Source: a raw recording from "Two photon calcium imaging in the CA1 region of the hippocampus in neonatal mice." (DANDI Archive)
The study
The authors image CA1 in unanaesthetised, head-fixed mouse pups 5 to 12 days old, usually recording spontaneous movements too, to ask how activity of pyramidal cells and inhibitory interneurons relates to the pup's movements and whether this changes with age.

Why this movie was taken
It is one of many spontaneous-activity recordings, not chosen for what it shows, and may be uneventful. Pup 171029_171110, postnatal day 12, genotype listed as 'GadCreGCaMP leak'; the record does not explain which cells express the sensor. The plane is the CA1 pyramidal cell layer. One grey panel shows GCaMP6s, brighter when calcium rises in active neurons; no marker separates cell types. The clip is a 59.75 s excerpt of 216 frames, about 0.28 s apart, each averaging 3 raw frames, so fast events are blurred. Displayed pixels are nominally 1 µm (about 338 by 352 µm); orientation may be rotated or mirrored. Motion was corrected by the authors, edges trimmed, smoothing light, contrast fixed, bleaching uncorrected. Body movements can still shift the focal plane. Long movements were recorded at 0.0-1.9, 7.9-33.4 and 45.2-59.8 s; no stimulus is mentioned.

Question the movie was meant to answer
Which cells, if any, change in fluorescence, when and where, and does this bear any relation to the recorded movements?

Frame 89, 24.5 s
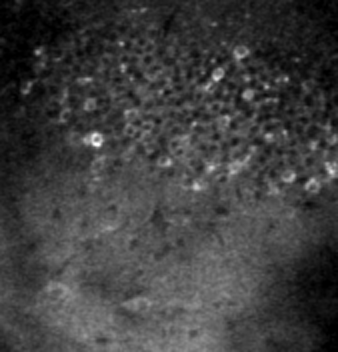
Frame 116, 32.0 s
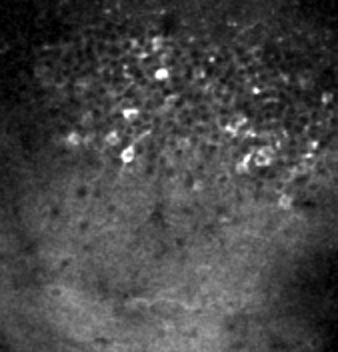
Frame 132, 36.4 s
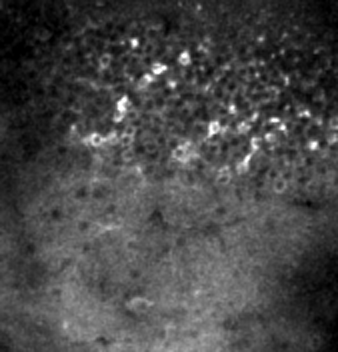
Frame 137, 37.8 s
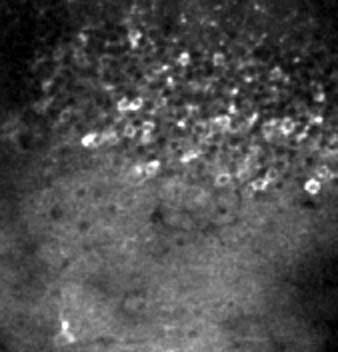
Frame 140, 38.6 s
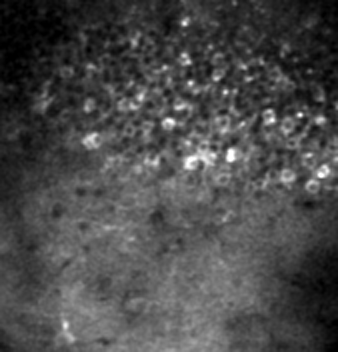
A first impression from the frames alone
Bursting follows a hidden tissue or brain state better than the listed movement. Seen: within one uninterrupted movement, the large neuropil cells fade at 23.9-24.5 s and again by 30.6-32.0 s, just when the layer becomes more active; they are clear at 13.6-20.3 s, when it is sparse, and sharpen at 25.6 s as it quietens. At 44.2 s, a second before the recorded onset, one large cell's outline and the streaked soma inside the layer are already back. Inference: posture, muscle tone or arousal may set both tissue depth and firing, so movement labels miss the relevant switch. Alternatives: the other depth simply contains more active cells, or the large cells' calcium truly falls when pyramidal cells burst.

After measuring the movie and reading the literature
Bursting returns as brain settles after movement
In one minute from one 12-day-old pup, 171 of 188 hippocampal cell sites that look the same in both image states were less active in one tissue position than in the other, and that position followed the brain's recent shaking more closely than a single long "moving" label suggests.

Depth, muscle tone and arousal could not be tested: there is no EMG, raw piezo trace, second colour or z-stack. What follows concerns one minute from one pup, with about two and a half state cycles.

The reader noticed that one long stretch labelled as movement holds two conditions. That is right. Judged only from neuropil below the cell layer, the picture alternates between two recurring textures: one at 9-22 s, 25-28 s and after about 47 s, the other at 4.5-8 s and 30-45 s, with an excursion towards it at 23-24.4 s. The layer shows about 6 new events per frame in the first and 22 in the second, including 30-33.3 s, still labelled movement. Of 188 cell sites that look alike in both, 171 are less active in the first; the difference survives in frames without shaking, so neither blur nor a new set of cells explains it. The index predicts activity better than the label (R2 0.55, or 0.50 dark-only, against 0.37).

Two supports fail. Nothing switches at 44.2 s; the index turns at 45.6 s, after the recorded onset. And the large cells have their own calcium changes, one being dim at 9-12 s after the texture had switched.

What is the hidden variable? Small distortions within frames show when the brain was shaken. They come in bouts and are absent at 25.5-33.3 s despite the label. Past shaking, fading over 4 s, predicts the texture at 0.93, against 0.24 with time reversed, and at 0.86-0.92 on held-out halves. So the texture mostly records recent movement. That is seen; mechanical creep-back is inference.

That movement also quiets the cells is published for this age, but this movie supports it weakly: activity fell after 3 of 6 bouts, those starting from high activity, and rose after the other 3, from low levels. Two other P12 pups show lower activity after shaking; this pup's other movie and two P7 pups do not show it significantly.

Activity still follows the texture once shaking is allowed for (partial -0.44), but with the cleaner dark-only index this is -0.36, p=0.06. Tone or arousal could add this; so could activity leaking into the index, as texture follows activity in other movies.

Processing: three-frame averaging hides brief shakes and blurs events, but the low-jitter test rules out blur as the main cause. Rigid correction leaves axial shift, tilt and warping, which the index cannot tell apart. The excerpt limits the number of cycles. Movement-linked z-drift in P11 CA1 is already in print. I judge this an ordinary labelling and motion issue, with a small open question about lasting state.

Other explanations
(1) An independent posture, tone or arousal state sets both tissue position and firing (about 15%). For: onsets follow D after decayed jitter is allowed for (partial -0.44, beyond all shifts); activity stays low at 13.5-17.5 s with little jitter (4.5 per frame); the same pup's other movie shows activity waves with little jitter. Against: with the cleaner dark-only index the partial is -0.36, p=0.06; D is largely predicted by past jitter; no early switch at 44.2 s. 
(2) Some activity leaks into D, inflating the fit (about 10% as the main cause). For: whole-field texture follows activity in 4 of 5 other movies (|rho| 0.64-0.88), and 678 neuropil texture at 0.50; the dark-only index does worse than D. Against: D's tie to jitter, a displacement measure. 
(3) A different depth shows different cells (about 5%). Against: 171 of 188 stable sites change the same way. Since stability was judged by lateral texture, a small brightness effect remains possible. 
(4) Chance alignment of slow traces or something else (about 5%): there are only about two and a half state cycles, so circular-shift tests are weak. 
(5) Large cells' calcium falls when pyramidal cells burst: partly true as description (both brighter in later movement periods), but n=2, unmarked cells, and cause untested. 
(6) Bleaching or one-way drift: rejected; the states recur.

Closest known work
Nearest: PMC9363116 (opened, passages): same dataset; movement lowers CA1 activity at P10-12. Differs: averaged on movement onset, no tissue displacement, no quiet spells inside long labels. 
PMC9762703 (opened, passages): P11 CA1 two-photon; residual drift found by template correlation and treated as missing; z-drift linked to movement periods, which nitrous oxide reduced. Differs: drift not related to activity. 
PMC7318612 (opened, passages): axial shifts of several microns in running adult mice alter apparent activity-running correlations. Differs: synapses, adult cortex, measured z. 
PMC5327464 (opened, passages): adult CA1; brain motion tied to locomotion onset, median 1.8 µm during runs. Differs: adult, not a slow return. 
PMC10352318 (opened, passages): P10-15 arousal scored with EMG and hippocampal LFP; makes the arousal rival plausible, no CA1 imaging. 
Left as new: only that, in one movie, an image-derived displacement trace with a seconds-long memory follows P12 CA1 activity better than the hand label.

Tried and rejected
Whole-field texture as depth index: follows activity in other movies, so replaced by masked neuropil. Large cells as depth markers: rejected. Instantaneous jitter as predictor of onsets within the label: none (rho -0.02). Decayed jitter within the label: rho -0.33 at 4 s, p=0.016, but not significant at 0.5, 6, 8 and 12 s. Lead-lag of D and onsets: flat peak at -1 to 0 frames, no order claimed. Large z jump from vanishing shadows: most persist. Blur as cause of lower counts: rejected in low-jitter frames. 'Each bout suppresses firing': dropped, 3 of 6. One script failed on syntax, rerun as a check.

